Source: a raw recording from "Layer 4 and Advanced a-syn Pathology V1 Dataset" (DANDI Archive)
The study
Alpha-synuclein preformed fibrils, which seed Lewy-like aggregates, were injected into mouse primary visual cortex (V1), and neuronal calcium was imaged there in vivo: layer 4 at 3-6 months after injection, and another mouse line at a more advanced stage.

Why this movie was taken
It is one of many runs collected to follow V1 activity after injection, and was not chosen for what it shows. It is a spontaneous activity run in live Scnn1a-Cre:GCaMP8s mouse 1004 at 3 months; the file does not say whether this mouse got fibrils or was a control. Two-photon imaging of GCaMP8s, a calcium indicator mainly in layer 4 excitatory neurons, brighter when they fire; it does not label aggregates. Left: fluorescence, fixed contrast. Right: same field, dF/F above each pixel's 30th percentile in this clip, black 0% to white +76%; fine speckle is noise, embossed edges are tissue motion. The clip is 150 frames over 59.6 s, 0.4 s apart, each averaging 4 raw frames (10 Hz), from raw frames 85-684 of 3000; averaging blurs fast events. Frames were rigidly aligned (largest shift 2 px), smoothed and downsized. No bleaching correction is stated. Scale not recorded; the picture may be rotated or mirrored.

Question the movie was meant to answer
Without a programmed visual stimulus, which cells in this field change in calcium signal, when, how often, and with what relation to one another?

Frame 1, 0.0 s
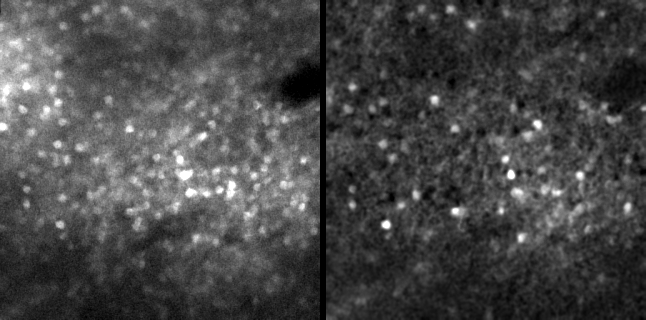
The system is the layer 4 circuit of primary visual cortex in a live mouse. These small, densely packed excitatory neurons are known to receive visual thalamic input, excite one another and pass activity mainly to layer 2/3, while local inhibition keeps their firing sparse. When a cell spikes, calcium enters through voltage-gated channels and GCaMP8s brightens, then dims as calcium is cleared. With no programmed stimulus, activity can still come from ongoing thalamic drive, recurrent input and arousal. The run asks which cells fire, how often and whether together. Seeded alpha-synuclein might alter that, but this mouse's treatment is unknown and aggregates are unlabelled.

At the start, the network is already active but sparsely: a dozen or more scattered cell bodies stand well above their own baselines, several in the central band of neurons, while many visible neighbours stay near theirs. Resting brightness is a poor guide to activity, since some bright somata show little rise, probably reflecting indicator level or resting calcium. A faint, diffuse elevation beside the central cluster may be active neuropil or out-of-focus cells. The dark, cell-free gap is probably a blood vessel. One frame cannot show whether these cells fired together or are at different stages of decay.

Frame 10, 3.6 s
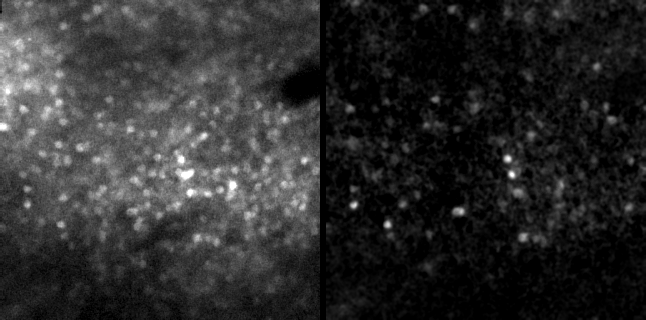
The layer 4 neurons follow staggered time courses, so the active cells seen at the start were not one synchronous burst. A neuron above the central cluster loses about half of its signal by 1.2 s and then stays weakly elevated, probably as firing slows and calcium is cleared. A small soma below the cluster peaks near 0.8 s and fades by 3.2 s. The cell just beneath the central pair climbs from 1.6 s to about 3 s, then falls, while a neuron at the field's flank is brightest late. The pair itself stays elevated throughout, which suggests repeated spiking, since a single GCaMP8s transient should decay sooner.

Between 3.2 and 3.6 s the diffuse signal drops across the whole field, leaving a few somata standing out. A field-wide fall is what shared neuropil input could produce, since neuropil signals in mouse V1 are known to rise and fall together over at least 200 µm [PMC5519560], perhaps with arousal. The cells shift only slightly and the resting somata keep their pattern, so loss of focus is a weaker explanation, though motion may add to it.

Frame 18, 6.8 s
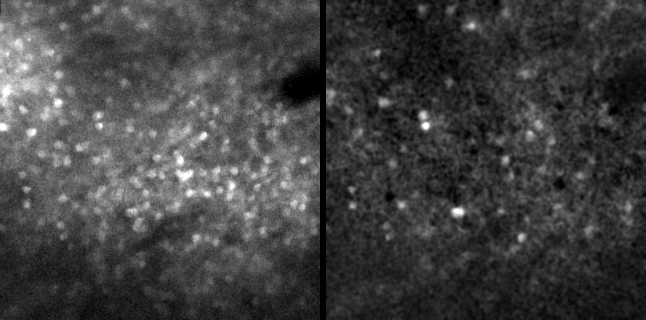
Activity in the layer 4 neurons passes from one small set of cells to another, with no population-wide burst. The central pair finally dims between 3.6 and 6.8 s, consistent with their spiking slowing and calcium being cleared. One late-active flank neuron fades too, but the one farther out stays moderately elevated to 6.8 s. Meanwhile a neuron in the quieter tissue on the flank side of the cluster brightens abruptly by 4.8 s and decays through 6.4 s, then rises again at 6.8 s, now with its adjacent neighbour clearly elevated. They may share input, but one joint event cannot show coupling. The soma below them stays elevated and strengthens by 6.4 s, suggesting repeated firing.

The diffuse signal falls at 4.0 and 5.6 s and recovers between, even in cell-poor tissue, while the resting somata keep their pattern. Repeated brief losses and returns fit fluctuating neuropil activity better than a lasting change of focus, although small movements remain possible. Many somata brighten and few dim as the signal returns at 6.8 s, so shared drive could contribute to the pair's joint rise.

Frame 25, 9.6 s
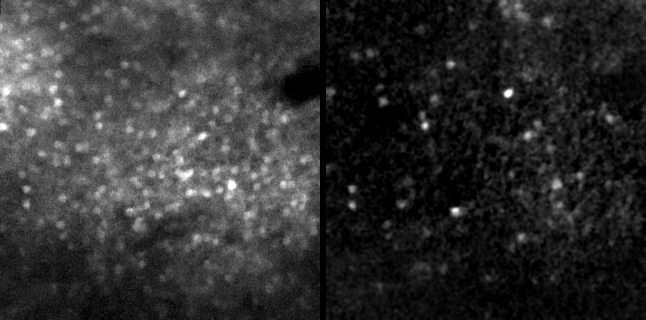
The layer 4 circuit recruits another small group of neurons while earlier ones fall out of step. The two adjacent flank neurons that rose together at 6.8 s now separate: one weakens from about 7.6 s and is nearly quiet by 8.8 s, while the other peaks near 8.0 s, is still strong at 9.2 s and dims by 9.6 s. Its persistence while the background falls supports real, probably repeated spiking. The divergence suggests that any shared input did not lock their firing.

Between 8.0 and 8.8 s, several separated somata strengthen, most clearly one above the central cluster, which peaks near 9.2 s and remains high. This could reflect brief common thalamic or recurrent drive. The diffuse signal also partly recovers by 8.8 s, but the strongest of these cells keeps rising after it falls again. The soma below the cluster fades to 8.8 s and then brightens at 9.6 s against a darker background, consistent with renewed firing.

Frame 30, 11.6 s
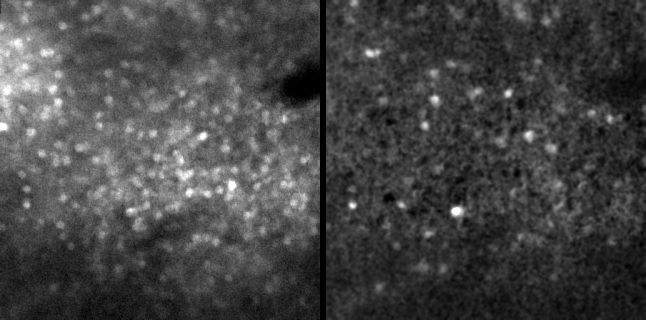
The layer 4 neurons keep handing activity over cell by cell, with slow declines beside new rises. The neuron above the central cluster fades gradually from 9.6 to 11.6 s, as does a soma on its flank side. These declines outlast a typical single GCaMP8s transient, so firing probably tapers off rather than stopping. The soma below the cluster remains strongly elevated throughout, best explained by continued spiking.

At the outer flank, one of two closely spaced neurons strengthens by 10.4 s while the other fades, so proximity again fails to predict shared timing. In contrast, two touching somata in the tissue above that flank climb together and stand out by 11.2 s, when the background has dipped, which supports real activity and perhaps common input. At 11.6 s, a neuron between them and the cluster and another within the central band brighten, but the diffuse signal rises field-wide too, so part of this apparent co-activation may be neuropil or motion.

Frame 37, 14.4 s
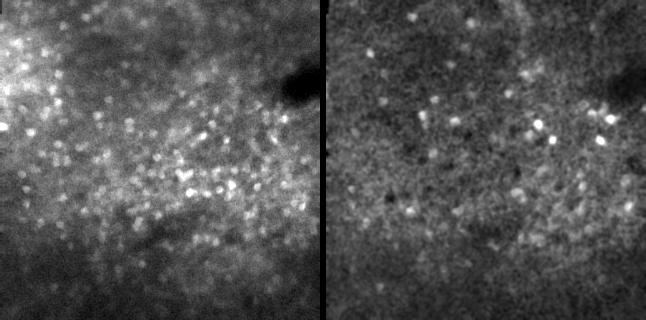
Layer 4 activity shifts toward neurons beside the presumed vessel while the long-active soma below the cluster falls quiet. That soma dims progressively from 11.6 s and is near baseline by 14.4 s, a decline of over 2 s that suggests its firing tapers off. Near the vessel, one neuron climbs from 12.4 s and is strongly elevated at 13.6 s; a neighbour joins it by 14.0 s, and both remain bright at 14.4 s. This staggered local recruitment could reflect shared thalamic or recurrent input, but does not demonstrate that one cell drove the other.

Between the central band and the vessel, one neuron peaks at 12.4 s, is lowest at 13.2 s and rises again to 14.0 s, indicating renewed spiking, while its neighbour stays active between those peaks. Elsewhere, two adjacent neurons are both elevated at 12.0–12.8 s and fade, but only one clearly recovers. The touching flank pair also separates, weakening the case for lasting common input. The diffuse signal falls at 12.8 s and then climbs to 14.4 s, as high as at any time so far. Some twenty scattered somata brighten with it around 14.0 s and few dim, which fits a field-wide increase in drive better than motion alone.

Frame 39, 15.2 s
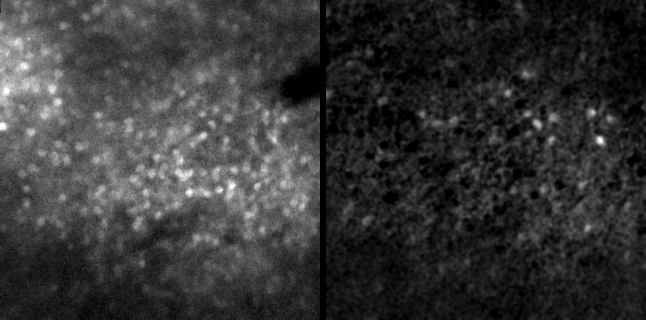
Activity stays concentrated in a small group of layer 4 neurons near the presumed vessel, while most other recently active cells dim. The neuron farther below the vessel remains strongly elevated through 15.2 s, consistent with continued spiking. Its bright neighbour nearer the vessel fades from 14.8 s, as a third cell beside it strengthens and then holds. The nearby pair on the side away from the vessel fades more slowly at first, then sharply by 15.2 s, while two somata next to that pair become distinct at 14.8 s and persist, possibly as staggered recruitment by shared input.

At 15.2 s the diffuse signal falls across the field and many scattered somata drop below baseline together, while resting fluorescence also softens. Calcium clearance should not take so many separate cells below baseline at once, so a shift in focal depth is likely. It probably exaggerates the fading and could have brought the newly distinct cells into focus; widespread silencing is not established.

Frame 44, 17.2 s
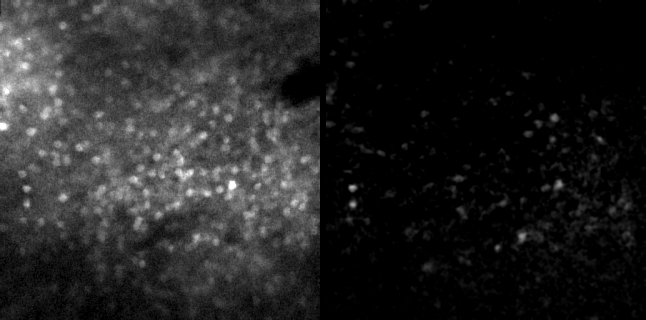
A tight group of layer 4 neurons on the flank far from the vessel brightens together as the vessel-side group winds down. Two neighbouring somata, near baseline at 15.2–15.6 s, are clearly elevated at 16.0 s, with two weaker ones beside them. The strong pair peaks at 16.8 s, about twice as elevated as at 16.0 s, then dims at 17.2 s. Both had been active earlier and were still weakly elevated at 14.8 s, so their dip and joint return may partly be the focus shift at 15.2 s. Their further growth while the background falls supports real firing, perhaps from shared thalamic or recurrent input, though 0.4 s averaging cannot resolve firing order. Many other somata that dimmed at 15.2 s do not return, which suggests that the tissue settled at a slightly different depth.

The persistent neuron below the vessel weakens gradually, nearly reaching background by 17.2 s, probably as its spiking subsides. In the central band and below it, a few cells become distinct at 16.4 s and remain elevated. Between 16.4 and 16.8 s the diffuse signal collapses across the field, even in cell-poor tissue, while resting somata stay sharp. That fits reduced neuropil activity better than defocus, but the tissue also jitters, and field-wide silencing of neurons remains unproven.

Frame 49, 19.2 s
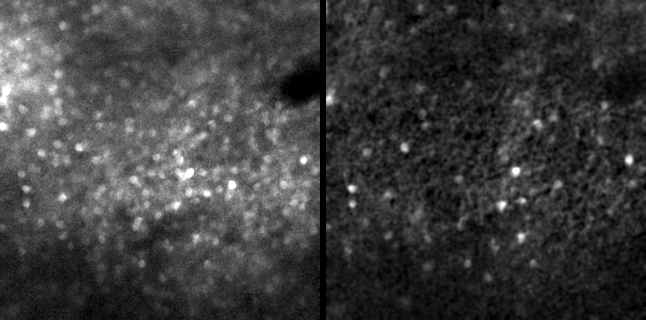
Layer 4 recruits a new, spatially scattered set of neurons in stages. A central-band neuron emerges at 18.0 s and a far vessel-side neuron becomes clear by 18.4 s; both hold through a brief background drop and strengthen to 19.2 s, as continued spiking would produce. A neuron in the sparser tissue toward the opposite flank joins by 18.8 s, while one below the central band climbs gradually to its brightest at 19.2 s. That cell's neighbour instead peaks near 18.8 s and dims, so closeness again fails to set timing. The widely separated, near-concurrent rises may reflect shared thalamic or arousal-related drive.

The flank pair stays elevated but separates: its lower member weakens by 18.4 s, then partly recovers by 19.2 s.

From 18.8 s the diffuse signal rises across most of the field, and about twenty somata brighten with almost none dimming. Neuropil activation together with the cells is the simplest reading. The vessel is too dark here to test for added stray light. The tissue jitters slightly until about 18.4 s, so motion may shape some of the weaker changes.

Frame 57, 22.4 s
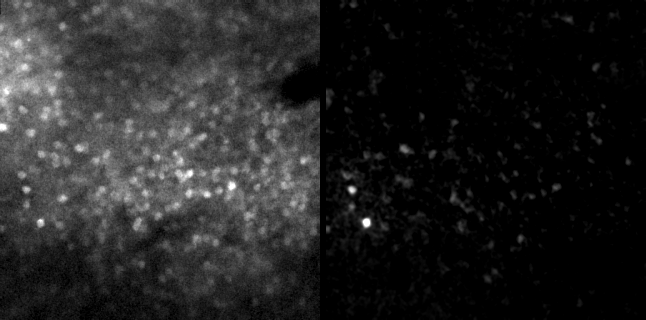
The scattered layer 4 group winds down cell by cell, and activity returns to the flank far from the vessel. The cell below the central band and the central-band neuron each lose about half of their signal by 20.4 s, then weaken further. The far vessel-side neuron lasts longest: it dips as the background falls, is still distinct at 21.2 s and reaches background only by 22.4 s. If shared drive helped start their activity, it did not impose a common ending; cells probably differ in how long they keep spiking.

On the flank, a soma below the earlier pair, inconspicuous until 21.6 s, stands out by 22.0 s and becomes the strongest responder at 22.4 s. The pair's upper member, dimmer at 20.4–20.8 s, rises again from 21.2 s and stays bright alongside it, while the lower member stays weak. This suggests a new, selective local burst, perhaps from shared input.

The diffuse signal collapses field-wide at 22.4 s. The tissue moves a little at this moment, but reduced neuropil activity could equally explain the fall. These two cells stay bright through it, supporting real spiking.

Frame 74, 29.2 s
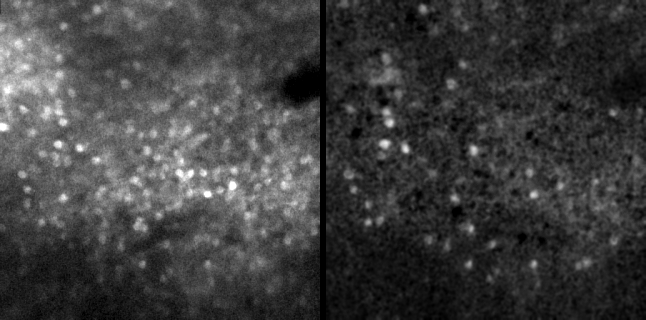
The layer 4 circuit passes through a lull of about 3 s, then recruits a new, scattered set of neurons in stages. From 22.8 to 25.6 s only a handful of somata stand above their own surroundings, chiefly the two flank cells. The visible field stays at the same depth meanwhile, so this is probably a real pause in strong firing. The upper flank cell fades first, while the lower dims over several seconds and is weak by 29.2 s, suggesting that its spiking tapers off.

By 26.8 s a neuron above the central band and another toward the vessel side are clearly elevated. The vessel-side cell then fades while a neighbour strengthens from 28.0 to 29.2 s, another local handover. A string of flank neurons above the earlier pair emerges by 28.0 s and is among the strongest at 29.2 s, possibly sharing thalamic or recurrent input.

The diffuse signal recovers from 25.6 s and rises widely by 29.2 s, perhaps partly neuropil drive. However, the tissue shifts slightly at about 26.0–26.4 s, just as many somata brighten, and others stay below baseline afterwards. The displacement may therefore exaggerate the recruitment, though not the lull before it.

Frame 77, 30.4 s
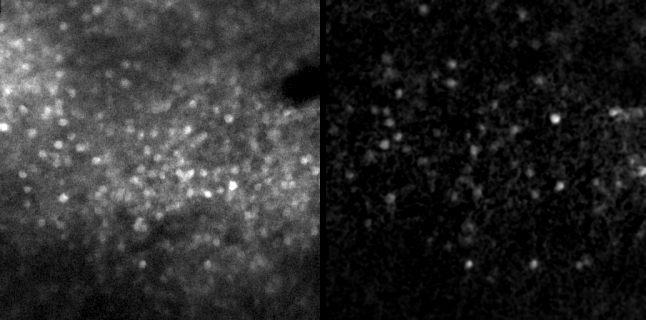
Two layer 4 neurons switch on almost together but follow different courses, as the flank string winds down. A neuron above the central band, only weakly elevated at 29.2 s, jumps to its brightest at 29.6 s and fades steadily by 30.4 s. That is the course expected of a brief spike burst followed by calcium clearance. A second neuron, between the central band and the presumed vessel, is near baseline at 29.2 s, clear at 29.6 s, strongest at 30.0 s and then holds, suggesting further spiking. Shared drive could explain the similar onset, but one coincidence is weak evidence.

Below that cell, one of two nearby neurons fades while the other becomes the stronger, another local handover. Two isolated somata below the central band stay elevated throughout.

The diffuse signal collapses across the field from 29.6 to 30.4 s, while the pattern of resting somata hardly changes. Reduced neuropil activity therefore explains the fall better than a focus shift. The flank string dims gradually over the same second, and the second neuron's persistence supports real firing.

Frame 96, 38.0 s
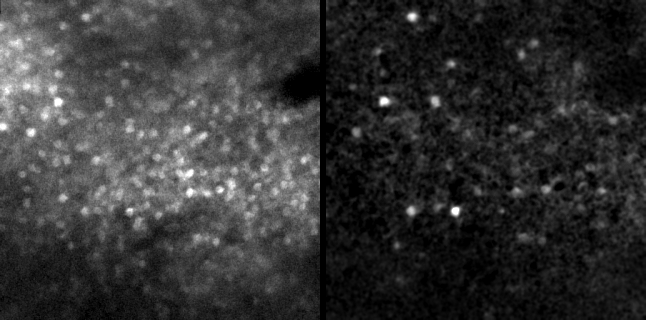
Layer 4 activity moves from the vessel side to neurons on and below the far flank, and part of the move is a brief event shared across the field. The vessel-side neuron that held at 30.4 s weakens over several seconds, with a short recovery at 32.4 s. A neighbour is bright at 34.0 s and again at 35.6–36.0 s and then fades, as do cells at the vessel-side edge, probably as firing tapers off.

A soma in sparse tissue above the far flank is elevated by 32.8 s and remains so to 38.0 s, suggesting repeated spiking. The soma below the central cluster, active early in the clip, strengthens again from 35.2 s and is the strongest cell at 38.0 s. One of its flank-side neighbours climbs from 35.6 s and peaks at 36.4 s. Between 35.6 and 36.4 s about 16 of some 160 measurable neurons begin to brighten, scattered from the flank to the far side, and few dim. Independent timing would rarely produce so many coincident onsets, so common thalamic, recurrent or arousal-related drive is likely. One flank neuron belongs to this event, while its neighbour appears only by 38.0 s, nearly as strong.

The diffuse signal collapses at 32.8 and 36.8 s and recovers between, rising sharply just before the shared event. A previously active central-band soma is below baseline at 38.0 s while its surroundings brighten, so a small focus shift may exaggerate its loss.

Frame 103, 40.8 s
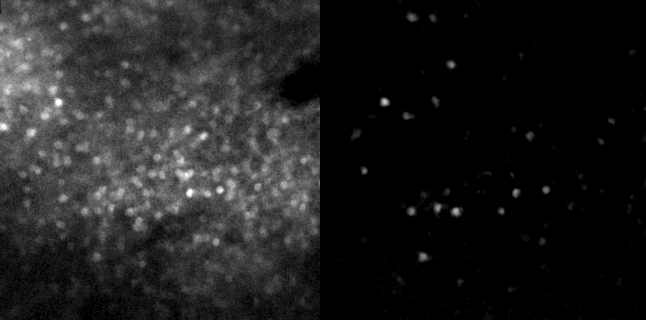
Layer 4 adds new neurons to the group already active on and below the far flank, rather than replacing it at once. The strongest cell below the flank falls steadily from its 38.0 s peak to about half by 39.6 s, then holds, as slower continued firing would produce. As it does, the soma between it and its earlier partner becomes distinct by 40.0 s, another staggered local recruitment. On the flank, the most recently recruited neuron stays bright throughout while its earlier-active neighbour fades. A soma just below them emerges at 39.2 s and persists.

A cell lower on that flank goes from near baseline at 38.8 s to its brightest at 39.6 s and loses half of that within about a second, as a brief spike burst followed by calcium clearance would produce. Two central-band neurons strengthen together to about 40.0 s, possibly through shared drive.

The diffuse signal rises at 39.2 s, then collapses field-wide by 40.4 s, while the resting somata keep their pattern. Reduced neuropil activity is therefore the better explanation, and the somata that remain distinct argue against circuit-wide silencing.

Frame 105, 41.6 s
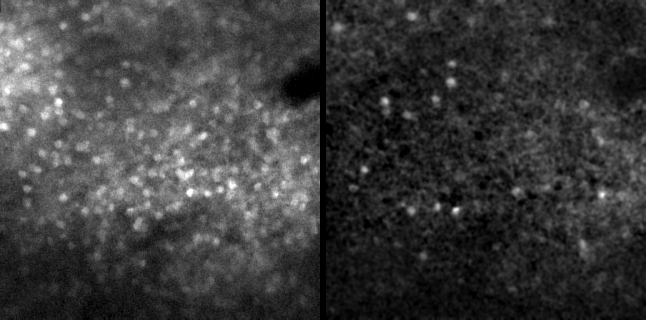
Layer 4 hands activity on again, as the recently co-active central neurons fall quiet and separate new cells switch on. Of the two central-band neurons that rose together, the one nearer the vessel side falls close to background by 41.2 s, while the other dims more slowly, so any shared drive did not give them a common ending. Their signal drops while the diffuse signal recovers, which fits firing subsiding and calcium being cleared better than background loss.

At 41.6 s a vessel-side neuron and one in the sparse tissue above the far flank both stand out, having been inconspicuous at 41.2 s. The second is the neuron that flashed at 29.6 s and has brightened several times since, so the same cell is being re-engaged. It lies just below a soma that is dimming. Three somata below the flank stay elevated, suggesting continued spiking, while one farther below fades.

The diffuse signal recovers field-wide, probably through renewed neuropil activity. A few central somata sit below baseline amid brighter surroundings, so a small focus shift may still contribute.

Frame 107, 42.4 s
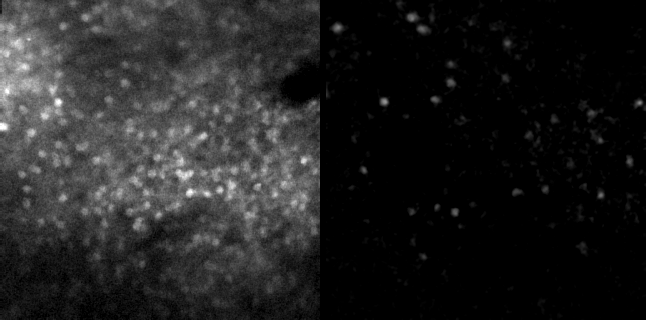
Layer 4 recruits two separate local groups as activity below the far flank subsides. In the sparse tissue above that flank, the neuron that had just switched on stays elevated at 42.0 s. A soma well above it, inconspicuous at 41.6 s, joins at 42.0 s beside a cell that was already active, and another at the outer edge strengthens. All three still stand out at 42.4 s, though dimmer, which supports real spiking and possibly shared input, though the recruitment is staggered.

Just beneath the presumed vessel, a neuron rises abruptly at 42.0 s, with a weaker one farther below. Both remain distinct at 42.4 s, while the earlier vessel-side neuron holds to 42.0 s and then dims. The three somata below the flank weaken by 42.0 s, before the background falls, so their firing probably is tapering off.

At 42.4 s the diffuse signal collapses field-wide while resting somata stand out crisply. Loss of focus would blur them, so reduced neuropil activity is the better explanation, although a small change of depth is possible. The faint vessel-side somata newly visible then are weak evidence of changed firing.

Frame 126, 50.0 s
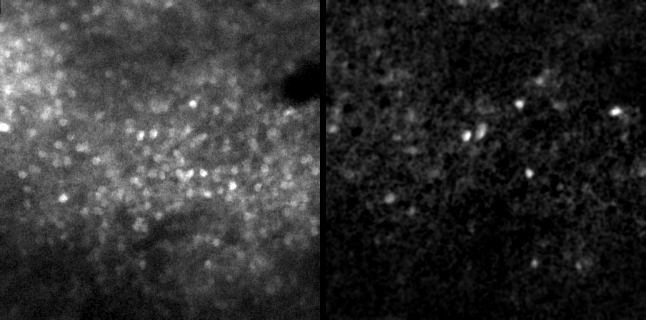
Layer 4 passes through another lull, then a few neurons fire strongly and out of step. At 43.2–46.4 s hardly any soma stands above its surroundings. The diffuse signal recovers at 44.8 s without the earlier cells returning strongly, which favours a real pause in strong firing, although focus may also have shifted.

The lull ends quickly: between 46.4 and 46.8 s about eight scattered neurons brighten as the diffuse signal rises and almost none dim. Among them, a neuron above the central band and one within it become clearly elevated. Both hold through the background drop at 48.8 s and remain bright at 50.0 s, most simply explained by repeated spiking. A cell between them fades by 48.8 s, so any shared drive did not sustain them all. A soma on the far flank also stays elevated.

Between 48.8 and 50.0 s two close neighbours on the flank side of the central band switch on, as does a neuron just beneath the vessel, while another vessel-side cell fades. The neighbours may share input, but one joint onset is weak evidence. Diffuse signal rises too, but these somata far exceed it, so neuropil or motion alone is unlikely.

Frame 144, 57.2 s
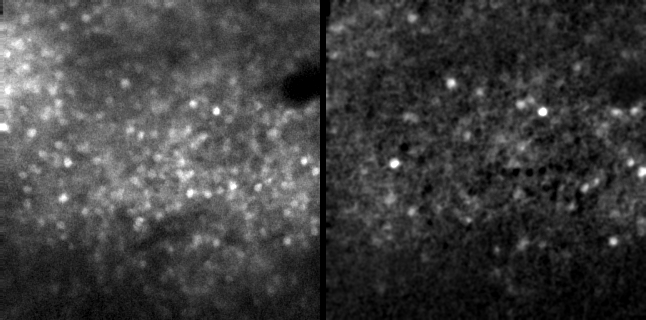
Layer 4 passes activity on in overlapping steps. The two flank-side neighbours separate: one fades by 51.2 s, while the other declines slowly to 57.2 s, so any common drive did not sustain both. The central-band neuron falls quiet by 52.4 s, but the one above it stays strong to 53.6 s before dimming, as prolonged firing that tapers off would produce.

Three closely spaced neurons low on the flank side stand out together from 53.6 to 54.8 s. They are the same three that were active at 41.6 s, so this is a return of one small set. One of them was already elevated at 52.4 s, so the onset is staggered. Recurrent shared drive is possible, but the resting somata also look more as they did near 40 s, so the tissue may have moved back to a similar depth. By 57.2 s three widely separated neurons are bright after being weak or inconspicuous at 56.0 s, with onsets at 56.4–56.8 s, possibly through broader thalamic or arousal input. The uppermost is the neuron above the far flank that has been re-engaged repeatedly since 29.6 s.

Diffuse signal falls at 52.4 s and rises widely from 56.0 s. Neuropil activation is possible, but a row of central somata drops below baseline by 57.2 s, so a focus shift probably contributes; the three brightest cells far exceed that change.

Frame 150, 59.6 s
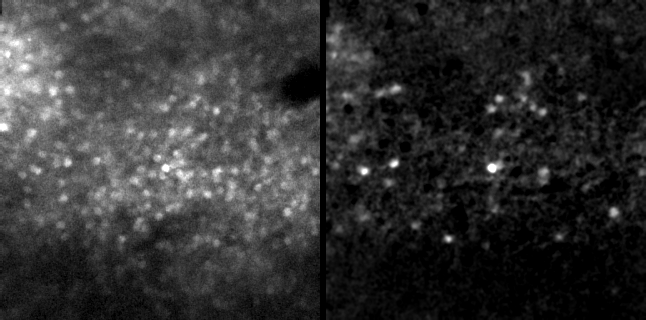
Layer 4 ends the clip as it has run throughout, with small groups handing on activity in overlapping steps. The three separated neurons that were bright together now diverge: the upper one fades by 58.0 s, the one toward the vessel dims over about 1.5 s as close neighbours briefly join it, and the flank cell weakens slowly but persists to 59.6 s. Any common drive did not sustain them equally.

A central-band neuron, faint at 58.0 s, rises steeply by 58.8 s and stays high, suggesting continued spiking. Beside the flank cell, a neighbour strengthens more gradually from 58.4 s, another staggered local recruitment, while a soma below the band emerges at 58.8 s and peaks near 59.2 s.

Diffuse signal falls first on the lower vessel side, then almost everywhere by 59.6 s. Uneven neuropil decline or tissue tilt could explain this. The central row recovers toward baseline as other somata drop below it, favouring a focus shift, but the central neuron's strong rise against this fall supports real firing.

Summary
Layer 4 excitatory neurons receive thalamic and recurrent input, while local inhibition is known to keep their firing sparse. Spiking admits calcium and brightens GCaMP8s, which dims as calcium is cleared. Throughout the minute, small, changing sets of neurons were active in overlapping steps, with no burst of the whole population. Scattered cells were already active at 0.0 s. Activity then strengthened near the presumed vessel (13.6–15.2 s), on the far flank (16.0–17.2 s), in a scattered set (18.0–19.2 s) and in two flank cells (22.4 s). After a lull (22.8–25.6 s), another scattered set emerged by 29.2 s. Around 36.0 s about a tenth of the measurable neurons switched on nearly together, and activity then centred on and below the far flank to 41.6 s. Another lull (43.2–46.4 s) preceded renewed firing, including the return of a trio at 53.6–54.8 s and a strong central neuron from 58.8 s. Many signals lasted seconds, suggesting repeated spiking. Diffuse signal repeatedly fell and recovered, mostly without a matching change in the resting image, so neuropil activity is the likelier source. Separate focus changes, clearest at 15.2 s, altered which cells could be seen.

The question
The movie answers this largely for this one minute. About 160 somata show a clear rise. Most have one or two onsets in the minute, and roughly one in ten has four or more. The busiest, above the far flank, has at least seven, from 29.6 to 56.4 s. After a peak, the signal typically halves in about 1.2 s, though some cells stay up for several seconds. The soma below the central cluster is active in the first 14 s, at 35–42 s and at 53.6 s. Timing is mostly independent: once the field-wide component is removed, neighbours are no more correlated than distant cells, at once or with delays up to about 3 s. The exception is 36.0 s, when 16 or 17 neurons start within 0.8 s, more than chance predicts. Coupling, firing order within 0.4 s and any effect of fibrils remain unresolved. In another model, fibril-injected mice showed more spontaneous activity and synchrony in layer 2/3 [PMC8643497], but this mouse's treatment is unknown. Focus shifts and the within-clip baseline may hide cells or make some seem to switch on or off.

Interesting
First, several somata stay elevated for seconds and then decline slowly, such as the one below the central cluster (9.6–14.4 s). This could mean tapering spike trains, or slow calcium clearance or indicator buffering. I am fairly sure of the duration, less of its cause. Cell-attached recording during imaging would separate them.

Second, the field-wide recruitment at 36.0 s joins cells far apart, while the neighbour-to-neighbour handovers seen near the vessel at 13.6–15.2 s and on the flank at 36.8–40.0 s do not exceed chance across the field. Broad thalamic or arousal drive would explain the first; a local relay is not needed for the second. Confidence is moderate, since it is one event in one minute. Counting coincident onsets over the full run, with pupil and running records, would test it.

Third, diffuse signal collapses and recovers within seconds, with lulls in somatic activity around 24 and 45 s. The changes are nearly field-wide but uneven in strength, and often leave the resting somata unchanged. Neuropil in V1 is known to fluctuate coherently over at least 200 µm [PMC5519560], and another run of this mouse fluctuates about as much. Neuropil activity is therefore my first choice over focus, but changes in light or blood cannot be excluded, because the vessel is too dark here to serve as a reference. A calcium-insensitive reference fluorophore and multi-plane imaging would distinguish them.

